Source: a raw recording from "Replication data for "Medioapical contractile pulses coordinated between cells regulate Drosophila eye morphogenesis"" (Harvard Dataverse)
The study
The authors film the apical surface of the retina in intact, living Drosophila pupae, through the opened pupal case, during lattice remodelling. They study actomyosin in the middle of the apical face (medioapical) of lattice cells, as opposed to the junctions. Each ommatidium has four central cone cells and two primary pigment cells, framed by secondary (edge) and tertiary (corner) lattice cells and bristles.

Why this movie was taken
It is one of several recordings in which a 740 nm two-photon laser was aimed at the medioapical network of one lattice cell, here a tertiary cell, in an eye that is wild type apart from the reporters. Green: Utr-GFP (F-actin); magenta: Sqh-mCherry (myosin II, weak and noisy, smoothed more); overlap is white. Single optical plane, 63x confocal, 0.085 µm per pixel, 180 frames 1.0 s apart. The laser acted after the 5th frame (about 4-5 s; the paper gives 6 s). The target, inferred from the images and not marked, is about 69% from the left and 66% from the top. Exact age is not recorded. Black borders are in the source, probably from drift correction; brightness may change with bleaching or focus.

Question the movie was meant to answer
What happens, if anything, to the shape and apical area of the targeted cell and its neighbours, and to their F-actin and myosin II, after the medioapical network is targeted?

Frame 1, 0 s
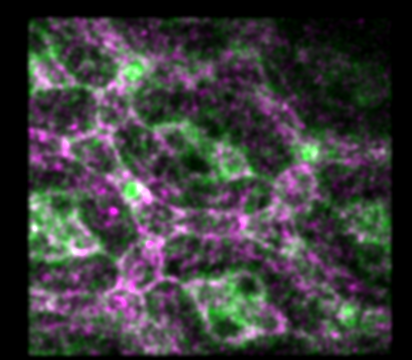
The pupal retina is an epithelium tiled by ommatidia, each with four cone cells enclosed by two primary pigment cells and framed by shared lattice cells and bristles. During remodelling, lattice cells narrow and settle into edge (secondary) or corner (tertiary) positions. From work in this and other epithelia, two contractile pools shape such apical faces: actomyosin along the junctions, and a medioapical network that spans the face and can pull the junctions inward. Contraction is balanced by pulling from neighbours and by the cell's own resistance, so disrupting one cell's medioapical network tests whether it holds that apical area small.

Before the laser acts, the tissue is intact. Utr-GFP marks F-actin-rich cone-cell clusters inside broader, dimmer primary pigment cells, and compact actin-dense spots among the lattice cells are probably bristles. Sqh-mCherry follows many lattice outlines, often together with F-actin, and also forms patches within the apical faces, so both pools appear to be present. The inferred target, a tertiary cell to the lower right of centre, holds a diffuse patch of F-actin with some myosin, consistent with an assembled medioapical network. Its borders are hard to trace here, and one frame cannot show whether the network is pulsing or how much tension it carries.

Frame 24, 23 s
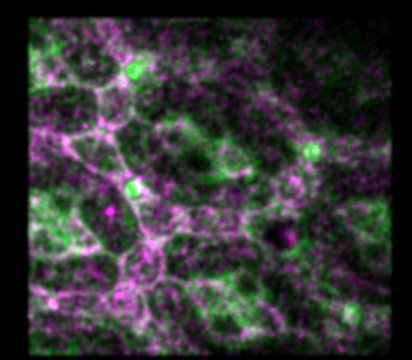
The targeted tertiary cell loses part of its medioapical network at the laser shot and begins to relax. The F-actin patch is gone from a small area by 5 s, the first frame after the laser, and this gap in both Utr-GFP and Sqh-mCherry roughly doubles, from about 1.3 to 2.7 µm², by 23 s. Loss this sudden and local fits laser disruption rather than a normal pulse. Bleaching could darken the spot too, but would not by itself make it grow.

A compact Sqh-mCherry-channel signal lies against the gap's far side from 5 s onward. It is no brighter than the myosin there before the laser, so it could be a surviving piece of the network that has lost its F-actin, though laser-induced autofluorescence would look similar. The F-actin just beyond it was already there before the laser and need not be a repair response.

The borders facing each other across the cell lie about 3.9 µm apart at first and about 4.4 µm apart by 23 s, as expected when an inward pull is lost. The two adjoining edge cells keep their medial actomyosin, although the one between the target and the nearest bristle already looks a little shorter. Cone cells hold their shape and the flanking bristles have barely moved, so there is no general tissue recoil.

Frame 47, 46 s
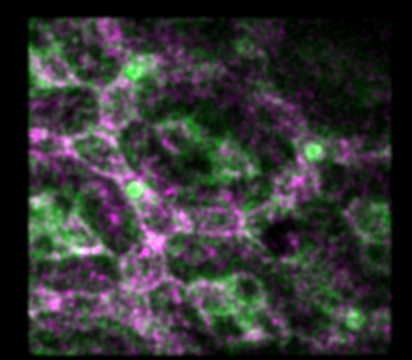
The targeted tertiary cell relaxes outward without rebuilding its medioapical network. The gap in Utr-GFP and Sqh-mCherry again doubles, to between 5 and 6 µm² by 46 s, and its facing borders move from about 4.4 to 5.2 µm apart. Simple bleaching would begin to refill and would not push junctions apart, so mechanical loss of an inward-pulling network is the better reading. The opening is slow compared with Xenopus epithelium, where cells opened about 3 µm within 18 s of a medial-apical cut (PMC6424563).

The compact Sqh-mCherry-channel signal beside the gap dims by about a fifth since just after the laser and gathers no F-actin. That argues against a new myosin build-up there; a remnant losing myosin or bleaching autofluorescence would both fit.

By 46 s two thin actomyosin lines diverge from the corner shared with the first edge cell and pass around the gap, so the junctions there seem to survive. The border facing the neighbouring ommatidium shifts most between about 30 and 45 s, and the two bristles flanking the target start to separate. The edge cell between the target and the nearest bristle keeps its medial actomyosin but becomes shorter, so the neighbours give way as the target widens.

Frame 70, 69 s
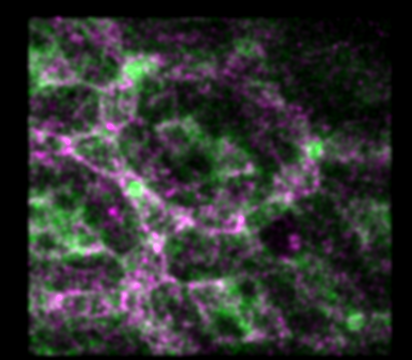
The targeted tertiary cell keeps relaxing, but more slowly, and still has no rebuilt medioapical network a minute after the laser. The gap reaches about 7 µm² and now extends around the compact Sqh-mCherry-channel signal, while the facing borders gain only about another 0.2 µm. A fast opening that decelerates is what a tensed but viscous tissue would show once one cell stops pulling. The two flanking bristles continue to move apart, so the strain is passed beyond the target itself.

The isolated signal holds its brightness with little F-actin. A contractile network re-forming should bring F-actin and myosin together and spread across the face, so a stranded myosin remnant or laser-induced autofluorescence fits better.

Myosin strengthens over tens of seconds at the target-facing corners of both adjoining edge cells, by about a quarter or more since 23 s. This could be recruitment under changed load, but a normal pulse or the crowding of a narrowing corner could also produce it. In a lattice cell at a neighbouring corner of the lattice, medial myosin also rises gradually. Faster flickers in this weak signal are mostly noise and cannot be read as pulses.

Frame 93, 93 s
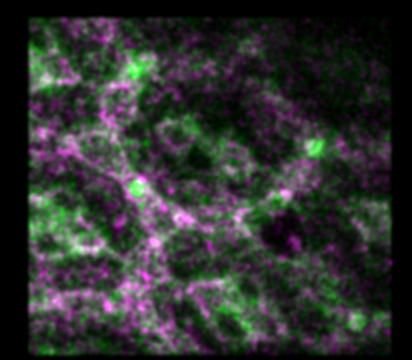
The targeted tertiary cell comes close to the end of its expansion. Its facing borders lie about 5.7 µm apart by 93 s, against 3.9 µm before the laser, and the gap is near 8 µm², its largest. The network has not re-formed in the centre, which stays dark in Utr-GFP and Sqh-mCherry. Because surviving junctions have moved apart, simple bleaching cannot account for the response. The isolated Sqh-mCherry-channel signal dims only slightly and gains no F-actin.

The two actomyosin lines diverging from the corner shared with the first edge cell are clear again by 93 s, and they enclose more than the gap: some meshwork survives in the target beside that corner. Myosin stays high at the corner where the second edge cell meets the target, and that edge cell has shortened by about a fifth since before the laser, so it is being compressed or is contracting into the space. The first edge cell's corner loses part of its earlier myosin rise over about ten seconds.

In the lattice cell at a neighbouring corner, medial myosin is about half as high again as at the start relative to the surrounding tissue, and the cell has begun to narrow. This looks like a slow contraction of its own. In the amnioserosa, medial pulses recur every 90–360 s (PMC4656187), so this pace is plausible.

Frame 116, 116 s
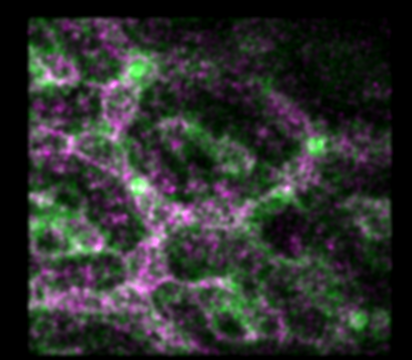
The targeted tertiary cell stops expanding and starts to strengthen its edges. Its facing borders remain about 5.7 µm apart between 93 and 116 s, suggesting that the surviving junctions and the neighbours now balance. The centre still lacks a medioapical network almost two minutes after the laser, and the Sqh-mCherry-channel signal on the far side persists a little dimmer without gaining F-actin, so it is not seeding one.

F-actin builds up along both borders diverging from the corner shared with the first edge cell. The border facing the neighbouring ommatidium gains about a fifth in this interval relative to the surrounding tissue, with no matching rise in myosin. The gap meanwhile narrows slightly, from nearly 8 to about 7 µm². The damaged region is therefore enclosed by an F-actin-rich rim, probably surviving junctions with added cortex. The flanking bristles still creep apart even though the target's width has levelled off.

The lattice cell at the neighbouring corner narrows from about 3.3 µm at the start to 2.6 µm by 116 s, while its myosin stays high across the face and gathers at one vertex. This fits a contractile episode lasting a minute or more, with no sign that the damage triggered it.

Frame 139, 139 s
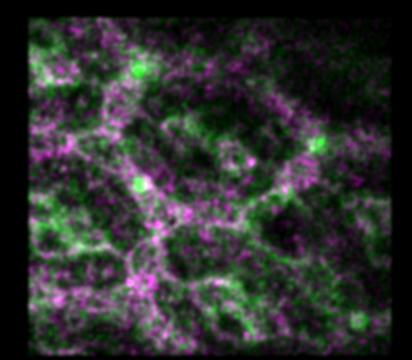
The targeted tertiary cell holds its expanded shape and continues to load F-actin onto its borders. The facing borders stay 5.7–5.9 µm apart through 139 s, so relaxation took place mainly in the first minute and a half and has not reversed. The centre remains depleted of both reporters, with the Sqh-mCherry-channel remnant still on the far side, so normal pulsed assembly has not resumed there.

The border facing the neighbouring ommatidium is much clearer at 139 s, running from the shared corner around the gap, because its F-actin keeps rising while its myosin does not. The border toward the primary pigment cell also brightens near that corner. Both lie where borders could already be followed before, which favours surviving junctions over a new wound-edge ring. Actin gained without myosin points to a reinforced cortex rather than a contractile cable, though this is a guess.

The lattice cell at the neighbouring corner stays narrowed, with myosin concentrated at one vertex and a clearer apical face. The edge cell between the target and the nearest bristle keeps medial actomyosin and remains shorter than at the start, so loss of the network is local while its mechanical effect reaches the neighbour.

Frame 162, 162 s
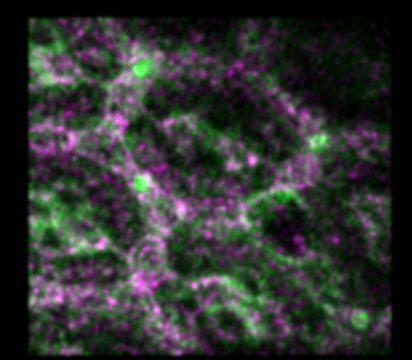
The targeted tertiary cell keeps its expanded outline and reinforces the rim with F-actin, still without a medioapical network across its centre. The facing borders remain about 5.7–5.9 µm apart and the gap stays a little over 6 µm². F-actin along the border toward the primary pigment cell forms a more continuous arc by 162 s, and the opposite border also keeps gaining. Myosin along them does not follow, so the cell probably adds cortical or junctional actin without yet pulling inward. Stretch or wound signalling could drive this; the movie reports neither.

Myosin gathers in a patch just inside the arc, between the border and the gap, and becomes distinct from about 150 s. F-actin there does not rise with it, so it is at most a first, incomplete step toward a network. The older Sqh-mCherry-channel signal on the far side has neither recovered nor vanished; it keeps the dim level reached earlier, as a stable remnant or persistent debris would.

In the lattice cell at the neighbouring corner, myosin is strongest at one vertex around 149 s and then eases by about a tenth, while its medial myosin falls as well. The contraction there may be ending, although the cell has not widened again.

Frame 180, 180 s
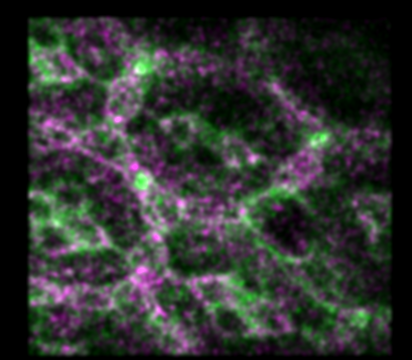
The targeted tertiary cell ends the recording expanded, with an F-actin-rich rim and no medioapical network across its centre. Its facing borders are about 5.8 µm apart, half as far again as before the laser, and its outline suggests that the apical area has roughly doubled. The F-actin arc toward the primary pigment cell stays close to its peak through 180 s, and the opposite border is at its brightest, so the reinforcement is sustained. The centre of the gap remains dark, while F-actin meshwork occupies the corner beside the first edge cell. The myosin patch inside the arc persists without extra F-actin, and the dim remnant on the far side is unchanged.

The opposite border now runs clearly from the shared corner past the gap, and an actin-rich line continues toward a bristle, as a continuous lattice boundary would. The bristles flanking the target are about 1.6 µm, or 11%, farther apart than at the start, so the relaxation has been accommodated across neighbouring cells.

In the lattice cell at the neighbouring corner, myosin holds steady at the vertex and the face stays narrow. The target is therefore alone in having lost its medial network.

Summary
The apical face of a lattice cell is shaped by junctional actomyosin, a medioapical network that can pull the junctions inward, and opposing tension from neighbours. At 0 s the target tertiary cell holds a diffuse F-actin patch with some myosin. By 5 s, the first frame after the laser, part of it is replaced by a gap of about 1.3 µm², which grows to nearly 8 µm² by about 90 s, then shrinks slightly but never refills. The target's facing borders move from about 3.9 µm apart to 5.2 µm at 46 s and 5.7 µm at 93 s, then stay there, so the apical face relaxes quickly at first and reaches a plateau. From about 90 s, F-actin builds up along both borders without matching myosin. A compact Sqh-mCherry-channel spot beside the gap dims slowly and then persists without gathering F-actin, so it may be a myosin remnant or laser-made debris. Elsewhere, a lattice cell at a neighbouring corner narrows by about a fifth as its myosin rises over a minute or more.

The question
The movie largely answers it. Loss of medial F-actin and myosin is clear at 5 s, and the apical face expands: its width grows by about half and its area roughly doubles (about 11 to 24 µm² from hand-drawn outlines, with an uncertain far border). This is what losing an inward-pulling network predicts, and bleaching cannot move junctions. The edge cell between the target and the nearest bristle keeps medial myosin but shortens from about 5.5 to 4.3 µm by 93 s, then partly recovers. The two bristles flanking the target separate by 11%, while other bristle pairs around the same ommatidium change by no more than 4%, which argues against uniform drift. A second recording of a targeted tertiary cell behaves the same way, with flanking bristles 14% farther apart. A single plane and the absence of a sham-targeted control leave focus and laser side effects as partial alternatives.

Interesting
1. The flanking bristles move apart mostly after 24 s and are still separating slowly after the target's own width has levelled off. One tertiary cell's medial tension may hold the lattice together over more than one cell. Confidence is moderate, as two recordings agree; sham-targeted eyes and z-stacks would test it.

2. F-actin on the target's border facing the neighbouring ommatidium nearly doubles relative to the field between about 30 and 170 s, and the arc toward the primary pigment cell also rises, while myosin there does not. Comparison borders elsewhere show no such rise. The cell may reinforce stretched junctions with actin before it can contract again, although a shift in focus could contribute. Confidence is moderate; a junction marker and inhibition of actin nucleators would separate these.

3. The centre stays empty for nearly three minutes, but actin meshwork remains in one corner and a myosin patch gathers just inside the reinforced border from about 150 s. Reassembly may have to start from the edges if damage removed membrane attachment or Rho signalling from the centre. Persistent depletion is fairly certain, its cause is not; longer recordings with membrane and active-Rho reporters would help.

